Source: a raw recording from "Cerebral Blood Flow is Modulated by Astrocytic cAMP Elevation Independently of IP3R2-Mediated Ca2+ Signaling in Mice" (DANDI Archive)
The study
The authors ask whether a rise in cAMP in astrocytes, the cells that wrap brain vessels, changes vessel diameter, and whether calcium release through IP3 receptor type 2 (IP3R2) is needed. Mouse cortical astrocytes express bPAC, a bacterial enzyme that makes cAMP under blue light.

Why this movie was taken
It is one of many recordings from IP3R2 wild-type and knockout mice given the same light pulse, for comparison; it was not chosen for what it shows and may be uneventful. This is an awake wild-type male, 15 weeks, somatosensory cortex seen from above with a one-photon macroscope. Albumin-mScarlet labels blood plasma, so surface vessels are bright; neither cAMP nor calcium is shown. Left: fluorescence. Right: smoothed change from the first 14 s (grey none, white brighter, black dimmer, ±5%). Bright lines along both walls mean widening, dark lines narrowing, one of each movement. Blue light is on from 14.2 to 15.2 s; dimming of all vessels during it is light leak. Excerpt of 0 to 89.4 s, 150 frames, 0.6 s apart, each averaging three raw frames. Small sideways shifts were corrected and broad brightness changes divided out; slow, even brightening can come from background bleaching. Scale not recorded.

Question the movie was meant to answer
Does the diameter of surface vessels change after the blue-light pulse, and if so in which vessels, in which direction and when?

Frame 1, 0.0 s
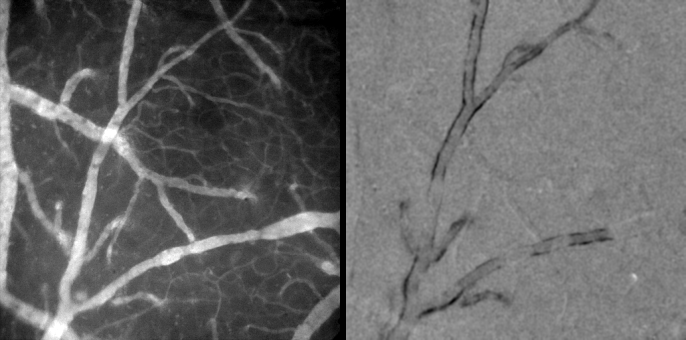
The pial vessels on this awake cortex spread blood over the surface before it dives into the tissue. Arteries are wrapped in ringed smooth muscle, whose calcium-driven contraction sets their diameter; veins have little muscle and move less. Beneath the pia, astrocyte endfeet cover penetrating vessels and capillaries and form the glia limitans under the surface arteries. In other work, astrocytes release both dilating and constricting signals, some linked to IP3R2 calcium release. Here blue light will make bPAC raise astrocytic cAMP, and the plasma label will report any change in lumen width.

No light has been given yet, but the vessels are not at rest. The forked tree and the branch running from its base toward the side carry paired dark wall lines, so these lumens are narrower now than their average over the 14 s baseline. The large vessel at the edge and the oblique one crossing the tree stay flat, although they are as wide or wider. This selectivity suggests the moving tree is arterial and the quiet vessels venous. Smooth muscle tone is probably fluctuating through spontaneous vasomotion or changes in arousal, so any later light response must be judged against this movement.

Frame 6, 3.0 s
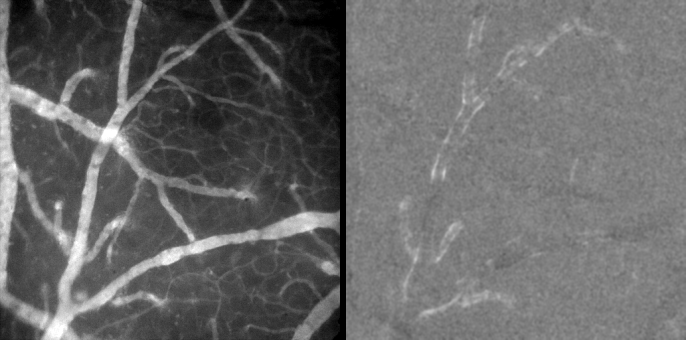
The arterial tree is swinging back and forth around its resting calibre rather than dilating steadily. It starts about 6% narrower than its baseline average, is near rest by 0.6 s, slightly wide by 1.2 s, narrow again from 1.8 to 2.4 s, and 2 to 6% wide along the fork and small side branches at 3.0 s. The long branch from the base has barely joined this last widening, so segments do not move fully in step.

Swings this quick are within reach of smooth muscle. In other work, optogenetically driven cortical arterioles began to constrict after about 0.27 s [PMC9481242], and pial arteries oscillate at 0.1 to 1 Hz, most in locomotion and slow-wave sleep [PMC9941497]. Fast vasomotion or arousal therefore remains the likelier cause. Heartbeat pulses fit less well, because each frame averages 0.6 s and so several beats; breathing may contribute. The large presumed veins stay flat, supporting the artery-vein distinction. A light response would have to outlast this flicker.

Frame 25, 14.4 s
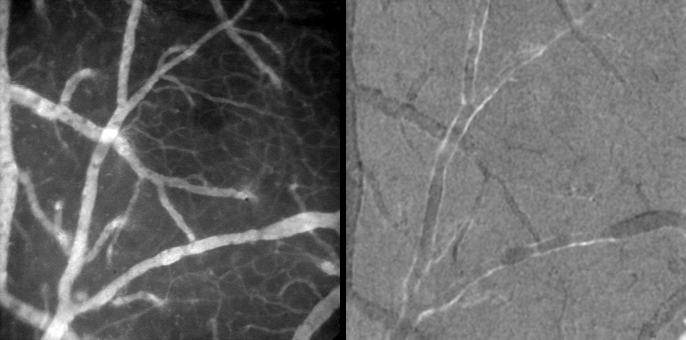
The arterial tree keeps changing calibre without settling at a new one, right up to the light pulse. At 6.6 s the trunk's walls change in opposite directions, so the tissue shifted sideways. By 7.8 s the trunk, arms, side branches and most of the long branch have widened together by up to 9%, which supports that branch being arterial. The tree is already narrower than baseline at 9.0 s, wide again at 10.2 s, and at 11.4 s shows its strongest narrowing since the start, 3 to 10% outside mid-trunk. Swings of this size every 2 s or so suit fast vasomotion, perhaps with arousal or body movement.

At 14.4 s, about 0.2 s into the light, paired bright walls again mark the arterial trunk, fork and long branch. The presumed veins dim without bright walls, as expected from light leak, so leak alone does not explain the arterial pattern. This widening had already begun at 13.8 s, before the light, and at 4 to 6% it is smaller than that at 7.8 s, so it is probably another spontaneous swing. bPAC has probably begun making cAMP, but signalling from astrocytes to muscle should take longer. What matters is whether the widening persists.

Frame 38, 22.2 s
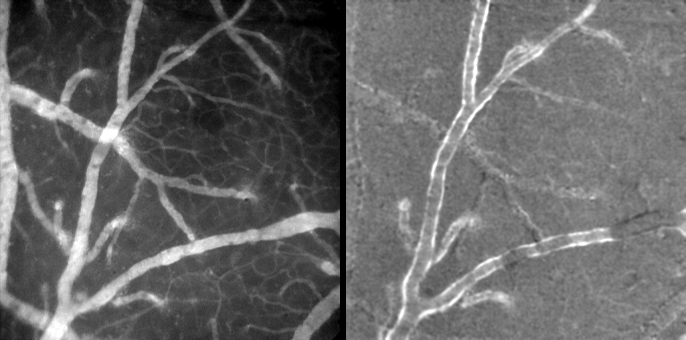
The arterial tree dilates after the light, but in separate swings. The first peaks at 15.6 s, 0.4 s after light-off: arms, trunk and side branches widen by 5 to 14%, mostly more than before the light, while mid-trunk gains only 2%. Nearly all of this is lost by 16.8 s. Smaller widenings follow at 18.0 and 19.8 s, and at 21.0 s opposite wall changes point partly to sideways tissue movement. At 22.2 s the trunk, both fork arms and most of the long branch are 9 to 15% wide, the trunk and thicker arm more than at any earlier point, and side branches join. The long branch's far end does not. The presumed veins brighten slightly without clear wall lines, so they show no clear widening.

Seconds are enough for astrocytic cAMP to trigger a relaxing signal to smooth muscle; in neurons, a cAMP-gated current peaked 1.2 s after a flash on bPAC [PMC8522238]. A response is therefore plausible. However, the first swing began before the light, and the collapse at 16.8 s argues against one steady relaxation. Arousal, perhaps from seeing the light, could also dilate the whole tree. Persistence remains the test.

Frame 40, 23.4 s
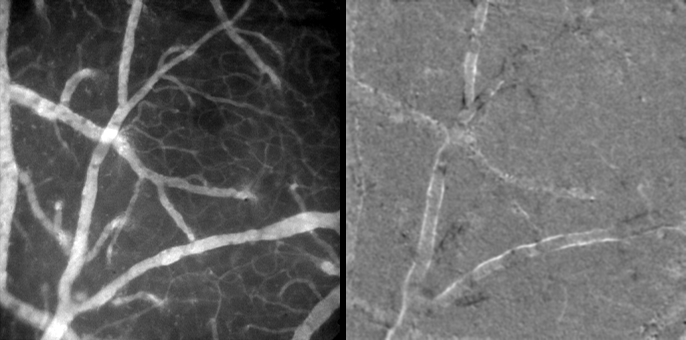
The arterial tree gives up most of its dilation within 1.2 s, and its smaller branches lose it first. At 22.8 s the trunk and long branch are still 7 to 10% wide while the short side branches and the thinner fork arm are already fading. By 23.4 s several side branches are 4 to 6% narrower than baseline, and dark walls at the fork show narrowing there. Mid-trunk, part of the thicker arm and the middle of the long branch remain up to 5% wide; single bright walls elsewhere may be sideways shift.

In other work, a cAMP-gated current in neurons took about 10 s to fall by half after a bPAC flash [PMC8522238], so a drop in astrocytic cAMP is unlikely to end the dilation this quickly. Renewed muscle contraction as arousal or movement passes fits better. The 22.2 s peak therefore fails the persistence test, though the width kept by mid-trunk leaves room for a small, longer-lasting component beneath the swings. The presumed oblique vein keeps its faint, patchy brightening, so that signal does not follow arterial calibre.

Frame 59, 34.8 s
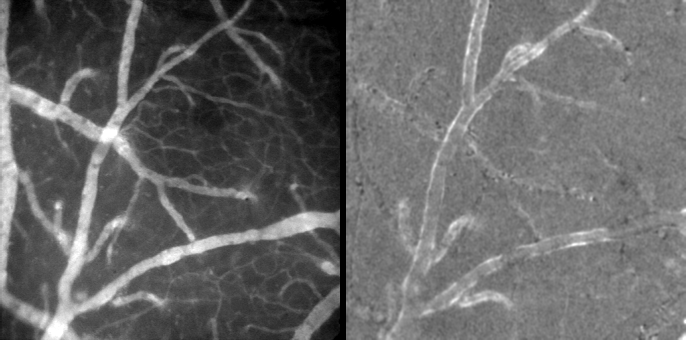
The arterial tree first swings around its resting calibre, then dilates more strongly twice. The fork and arms are narrow at 25.2 s, but the whole tree widens by 3 to 7% at 26.4 s and again at about 28.2 s, with troughs between; at 29.4 s the side branches are 6 to 8% narrow along part of the tree. Mid-trunk stays 1 to 4% wide until it too reaches baseline at 29.4 s. By 31.2 s strong paired bright walls mark widening of up to 13% in the trunk and thicker arm. Most of this fades by 32.4 s. At 34.8 s the tree is wide again, but the balance has shifted: the trunk and thicker arm widen less than at 31.2 s, the thinner arm and small side branches as much or more.

The swings therefore continue every 2 s or so about a lower mean, and this shift toward small branches points to differences in smooth muscle tone rather than one shared pressure. Arousal, movement or vasomotion could drive it. A delayed cAMP effect is possible, but the return to rest argues against one continuous dilation since the pulse. The presumed oblique vein shows no clear widening.

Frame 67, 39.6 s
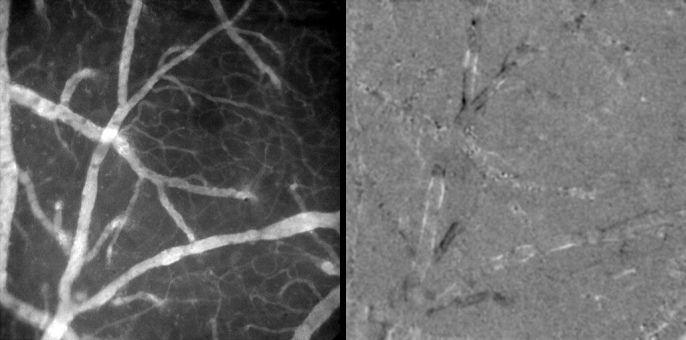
The arterial tree dilates twice more, strongest at 38.4 s, then constricts quickly, with small branches leading. Trunk, arms, side branches and much of the long branch are 6 to 14% wide at 35.4 s. Most of this is lost by 36.6 s, when the trunk is near baseline; the presumed veins also change texture then, suggesting movement or defocus, but the arterial lumen itself is narrower. The tree widens again from 37.2 s, reaching 15% in the thicker arm at 38.4 s. By 39.0 s most side branches have faded while trunk and long branch remain wide; 0.6 s later the side branches, fork base and thinner arm are at or below baseline. Mid-trunk, part of the thicker arm and, faintly, the middle of the long branch stay wide.

This repeats the 23.4 s pattern closely. Narrow and wide stretches along one continuous lumen fit local differences in smooth muscle contraction or wall stiffness better than uniform pressure recoil. Repeated dilation and constriction suggests vasomotion or arousal; cAMP could modulate it, but swings still return the arms close to baseline 24 s after light-off. The presumed oblique vein shows no consistent widening.

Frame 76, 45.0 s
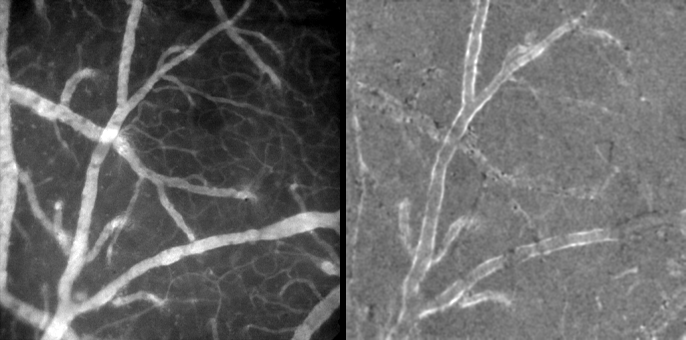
The arterial tree redilates within about 1.2 s of its last constriction and then swings twice more, ending wide almost throughout at 45.0 s, about 30 s after light-off. At 40.8 s the trunk, fork, side branches and long branch are 4 to 9% wide; at 41.4 to 42.0 s the trunk near the vein crossing loses this and side branches fade. The tree widens again at 42.6 s, and by 43.8 s the trunk near the crossing and one side branch are narrower than baseline. Side branches widen first at 44.4 s, and 0.6 s later the trunk, both arms and most of the long branch carry strong paired bright walls. The long branch's far end again stays out.

The mid-trunk stays 4 to 6% wide and the middle of the long branch slightly wide in the troughs too, so smooth muscle there may have settled at lower tone, with faster swings in muscle tone on top. A slow cAMP effect could contribute, but so could arousal or vasomotion; 5 s is too short to decide. The oblique presumed vein shows no clear widening, and the edge vessel's faint, mostly one-sided line could be tissue shift.

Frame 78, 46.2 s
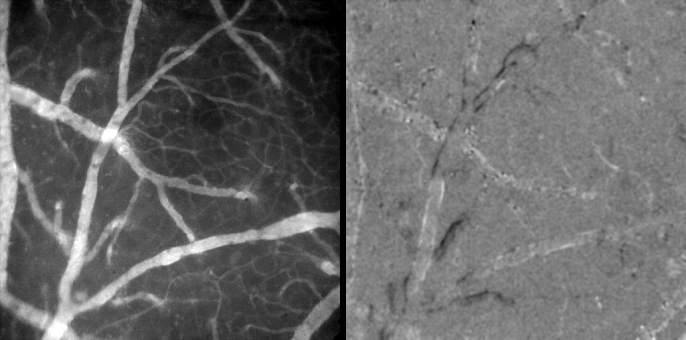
The arterial tree loses its widening within 1.2 s, again from the small side branches first. At 45.6 s these branches are fading while the trunk, both arms and the long branch still carry paired bright walls. By 46.2 s the side branches and part of the thinner arm are narrower than baseline. Near the vein crossing and along the thicker arm, the dark line is mainly on one wall, so part of that change is probably sideways shift.

Mid-trunk stays about 3% wide and, more faintly, so does the middle of the long branch, as in the troughs at 23.4 and 39.6 s. So fast a swing in neighbouring segments beside such steady width suits muscle that reacts at different speeds along the vessel. Mid-trunk had reached baseline only briefly, at 29.4 s, so a modest slow widening since the light is possible there. A cAMP contribution could explain it, but vasomotion or arousal could too. The presumed oblique vein keeps its patchy brightening without clear widening.

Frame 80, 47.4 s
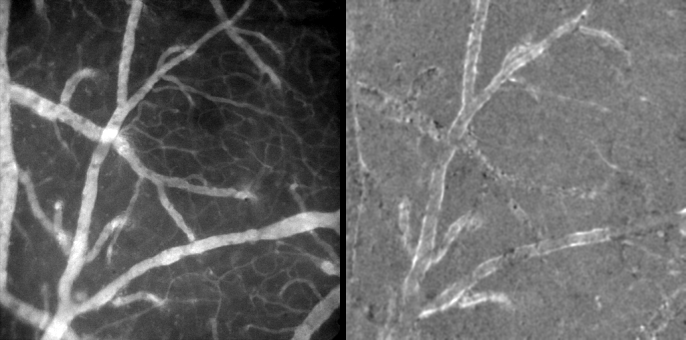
The arterial tree swings from narrow back to wide within 1.2 s, with small branches leading this dilation as they led the constriction. At 46.8 s a short side branch beside the long branch's base is already wide, while the other side branches are only back near rest. By 47.4 s paired bright walls run along the trunk, both fork arms, the side branches and much of the long branch, but its far end again stays out.

Wide at 45.0 s, narrow at 46.2 s and wide again now makes a cycle of about 2.4 s, the same spacing as the swings before the light. That is faster than the slow vasomotion best known in cortex, near 0.1 Hz, but pial arteries in mice also oscillate at 0.3 to 1 Hz, most in locomotion and slow-wave sleep [PMC9941497]. Such an oscillation of muscle tone fits this swing; heartbeat should largely average out within each frame, though breathing could contribute. The oblique presumed vein again does not widen, and rapid reversal 32 s after light-off remains unlike a sustained cAMP response.

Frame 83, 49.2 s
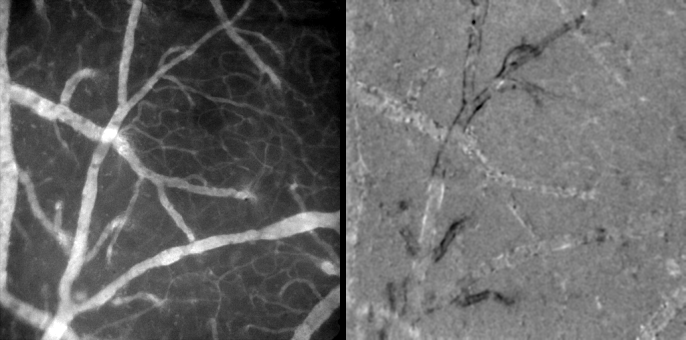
The arterial tree completes another swing, peaking at 48.0 s and constricting by 49.2 s, 34 s after light-off. At the peak, paired bright walls line the trunk, both fork arms, side branches and most of the long branch. The side branches are near rest by 48.6 s, when the trunk and long branch are still moderately wide. At 49.2 s the side branches, fork, both arms and the trunk around the vein crossing are narrower than baseline, most strongly a side branch of the lower trunk, by 14%.

Mid-trunk just below the crossing stays about 4% wide, directly beside a narrowed stretch. A pressure pulse would cross this field in milliseconds, so pressure alone fits this boundary poorly; muscle that reacts more slowly or more weakly there, or a stiffer wall, fits better. The side branches have led most swings by a fraction of a second, so their muscle probably reacts first. The long branch is nearly at rest, so its residual widening is not stable. The presumed oblique vein does not narrow with the artery, and no sustained cAMP dilation is evident.

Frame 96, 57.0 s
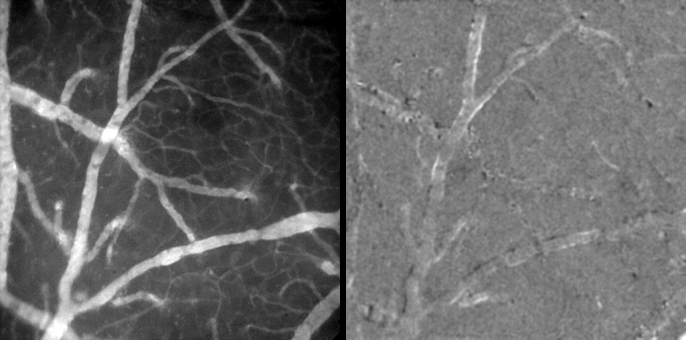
The arterial tree now constricts more deeply and for longer than in the preceding swings, then recovers. It is still narrow at 49.8 s. At 50.4 s the side branches are wide while the trunk near the vein crossing and the thicker arm are slightly narrow, so the tree is briefly out of step. From 51.0 s the trunk, fork, arms and long branch narrow; at 52.8 s dark walls are strongest and side branches have joined, one losing 20% of its width. Side branches recover by 53.4 to 54.0 s while larger branches stay narrow, then narrow again with the rest at 54.6 s, although the mostly one-sided line on the trunk suggests some shift. Most of the tree nears rest by 55.8 s and widens modestly by 57.0 s.

Narrowing of the trunk for about 4 s probably reflects smooth muscle contraction, with the faster swings on top. Mid-trunk loses its residual width too and becomes about 4% narrow, so its wider state was not permanent. Vasomotion or arousal could cause this, as could a delayed astrocytic constricting signal, but its brief course 36 to 40 s after light-off does not single out cAMP. The presumed oblique vein does not constrict.

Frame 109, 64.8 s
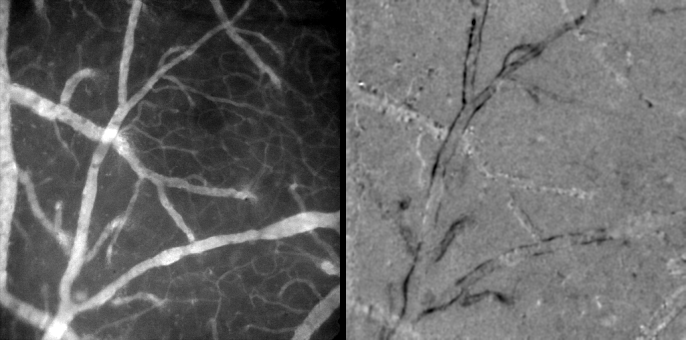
The arterial tree swings through three more dilations and ends in a strong, nearly tree-wide constriction about 50 s after light-off. It peaks at 57.6 s, and at 58.2 s paired bright walls still line the trunk, both fork arms and the long branch while side branches have already lost most of their widening; the far end still does not widen. By 59.4 s both arms and the side branches are narrower than baseline while mid-trunk stays slightly wide. The whole tree widens again at 60.6 s and at 62.4 s, is near rest at 63.6 s, and by 64.8 s dark walls run along the trunk, arms, side branches and much of the long branch, which are 3 to 12% narrow.

Mid-trunk resists this narrowing, staying at baseline, probably because its muscle reacts more weakly or its wall is stiffer. Deep constrictions at 52.8 and 64.8 s could reflect slow vasomotion with faster swings on top, but two are too few to establish a rhythm. Returning below baseline argues against sustained cAMP dilation; a delayed constricting signal would need to persist. The presumed oblique vein and its tributaries brighten faintly without constricting, possibly from bleaching background.

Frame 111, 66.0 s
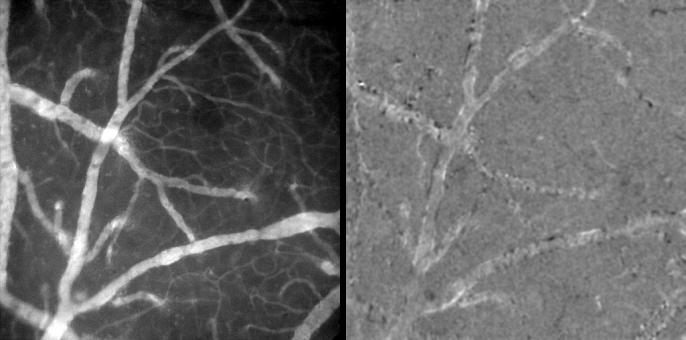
The arterial tree reverses its strong constriction within 1.2 s and ends at or slightly above baseline, about 51 s after light-off. The small side branches recover first: by 65.4 s their dark walls are largely gone and the one beside the base of the long branch has brightened, while the trunk near the vein crossing, the trunk's base, the thicker arm and much of the long branch are still narrow. By 66.0 s the lower trunk, fork, thinner arm and long branch brighten, but partly across the whole lumen rather than as crisp wall lines, so some of this may be signal rather than width. Just below the crossing, opposite wall changes point to sideways shift.

So brief a narrowing belongs with the fast swings of 2 to 3 s rather than a slow vasomotor cycle, so pairing it with the longer constriction at 52.8 s looks weak. It also argues against a persistent cAMP-driven constriction. The presumed oblique vein stays patchy, without clear widening.

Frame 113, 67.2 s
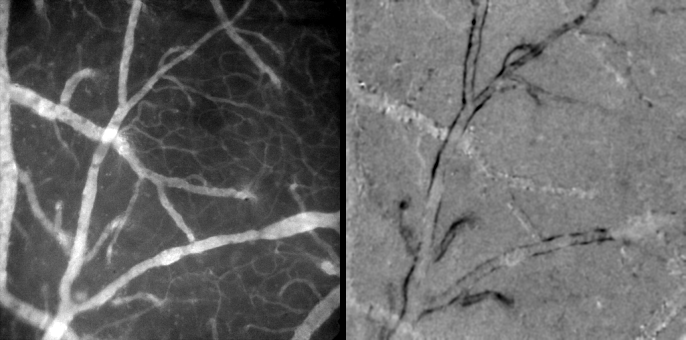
The arterial tree constricts again within 1.2 s, strongly and almost throughout, 52 s after light-off. At 66.6 s the side branches and fork begin to narrow while the trunk darkens mainly along one wall, partly a sideways shift. By 67.2 s both arms, the side branches and the middle and outer long branch carry paired dark walls, with losses of 6 to 14%. A side branch beside the lower trunk also darkens at its rounded end, probably where it dives as a penetrating arteriole, so the narrowing may reach the endfoot-wrapped vessels.

This trough comes 2.4 s after the one at 64.8 s, close to the cycle near 46 s, so it probably belongs to the same fast oscillation of muscle tone, here riding on a lower mean width. Mid-trunk narrows least, as before. The presumed oblique vein stays faintly bright without narrowing, so whole-field dimming is not the cause. A delayed cAMP-driven constriction would need to outlast these reversals.

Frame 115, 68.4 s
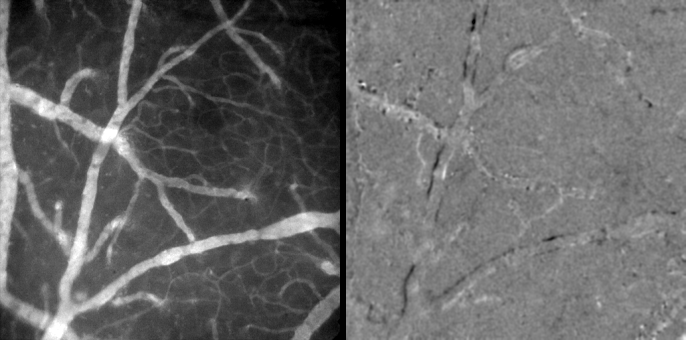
The arterial tree releases most of its constriction within about 1.2 s, again from the small branches first, and nears resting calibre 53 s after light-off. By 67.8 s the side branches have lost nearly all their dark walls, including most at the rounded end where one probably dives, and the one beside the base of the long branch is slightly bright. The thicker arm, trunk and outer long branch still carry dark walls then. At 68.4 s the thinner arm's looping branch is at or just above its resting width, while the thicker arm keeps patchy narrowing of about 4%. Dark lines on one wall of the trunk and long branch, partly matched by brightening opposite, mostly reflect sideways shift.

Release in small branches first, with the trunk following, repeats the order of earlier swings and suits small arterioles whose muscle reacts sooner. No sustained cAMP-driven constriction is evident. The presumed oblique vein and its fine tributaries stay faintly bright without following the artery.

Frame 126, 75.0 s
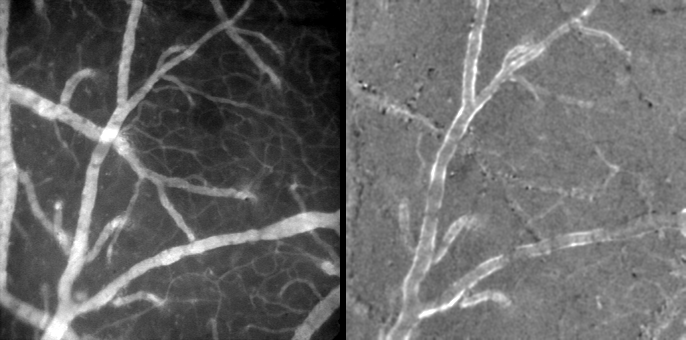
The arterial tree narrows once more at 69.0 s, dilates modestly, narrows partly and briefly, then dilates strongly almost throughout, about 60 s after light-off. At 69.0 s the arms, trunk and side branches are 4 to 9% narrow. By 70.2 s the side branches widen by up to 9%, and through 72.0 s the trunk, thicker arm and long branch stay moderately wide with most side branches alongside them. By 73.8 s the thinner arm, several side branches and the trunk near the vein crossing narrow, though the trunk's mainly one-sided line includes some shift; mid-trunk and part of the thicker arm stay wide.

At 75.0 s paired bright walls line the trunk, arms, side branches and most of the long branch, which are 5 to 13% wide. The branch that probably dives beside the lower trunk widens too, so penetrating arterioles may share the dilation.

Reversal within 1.2 s again fits fast swings of muscle tone, perhaps enlarged by arousal. So strong a dilation this late, after repeated constrictions, does not single out cAMP. The presumed oblique vein shows no clear widening.

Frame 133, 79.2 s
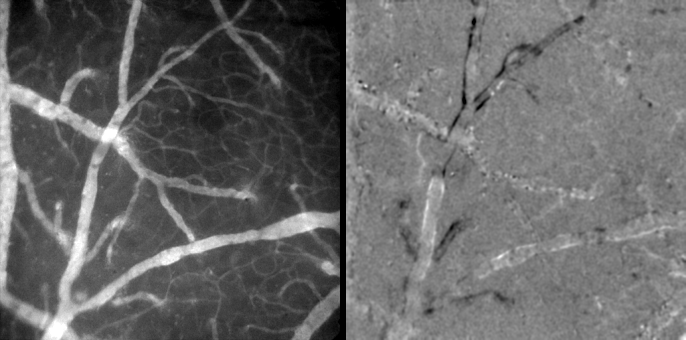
The arterial tree holds and deepens its dilation from 75.0 to 76.8 s, reaching the greatest width so far, then loses most of it by 78.0 s and partly constricts by 79.2 s, 64 s after light-off. At 76.2 and 76.8 s the thicker arm is 19% wide, the trunk 12 to 17%, the long branch about 10 to 14%, and side branches stay wide; even mid-trunk gains 12%. The side branches fade first, at 77.4 s. Several successive wide frames suit smooth muscle relaxation across the whole tree.

By 79.2 s the thicker and thinner arms, the trunk around the vein crossing and the side branches are narrower than baseline, with some one-sided shift. Mid-trunk stays wide while the middle of the long branch is close to baseline, and the mid-trunk boundary below the crossing recurs where it did at 49.2 s, so a fixed local difference in muscle or wall stiffness is likely. Mid-trunk joins this slow dilation yet hardly follows the fast swings. Arousal or movement probably drove this transient; it is not sustained cAMP dilation. The presumed oblique vein does not follow.

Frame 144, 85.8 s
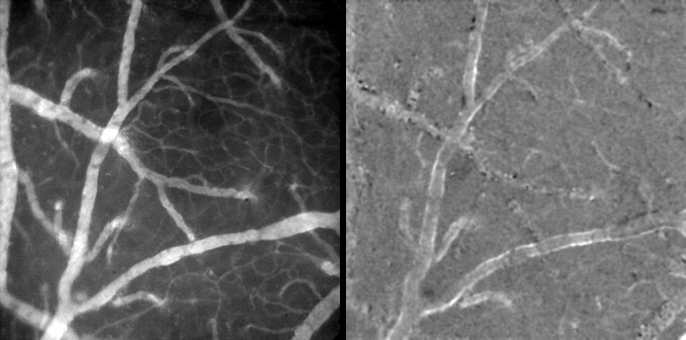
The arterial tree narrows twice, the second time only slightly, and then dilates modestly almost throughout by 85.8 s, about 71 s after light-off. The side branches recover first again, slightly wide at 80.4 s. At 81.0 s side branches, arms and trunk narrow together; at 81.6 s the side branches are already recovering while the trunk near the vein crossing is 8 to 9% narrow, at least as much as at 79.2 s. The one-sided line at the trunk's base is probably shift. The tree widens at 82.2 to 82.8 s, side branches most, narrows slightly around the fork at 84.0 to 84.6 s, then gains paired bright walls along trunk, arms and long branch, with two side branches widening by 7 to 10%.

Troughs 2 to 3 s apart continue the fast oscillation, and small branches again turn before the trunk. Mid-trunk resists narrowing at the same boundary each time, supporting a fixed local wall or muscle difference. A late cAMP effect cannot be excluded, but nothing singles it out. The presumed oblique vein stays patchy without clear widening.

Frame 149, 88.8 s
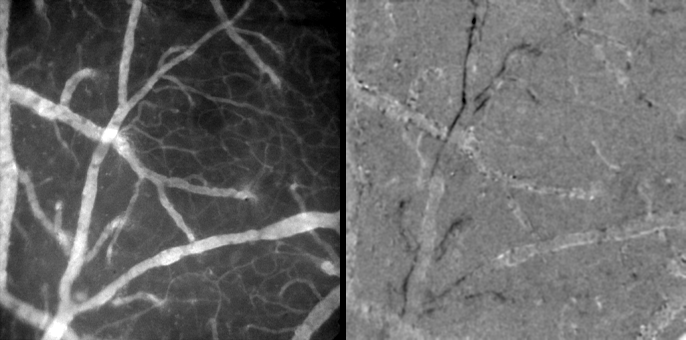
The arterial tree peaks at 86.4 s, then constricts in two steps with a partial redilation between them, ending narrowed in its arms, upper trunk and smaller branches about 74 s after light-off. Side branches lose their widening first by 87.0 s, and at 87.6 s they and the fork region narrow. They are back near rest or slightly wide at 88.2 s, then narrow again at 88.8 s, by 4 to 7%, including the rounded end that probably dives and the thinner arm's looping branch. Dark lines mainly along one wall of the thicker arm and trunk include sideways shift.

Reversal on successive samples is at the limit of what this frame rate can follow; brief, incomplete contractions of muscle could produce it, and breathing could add to it. Mid-trunk and the middle of the long branch stay close to baseline beside narrowed stretches, again suggesting local wall or muscle differences. The presumed oblique vein brightens patchily without constricting. No sustained arterial change attributable to cAMP has emerged, though one recording cannot exclude a small effect.

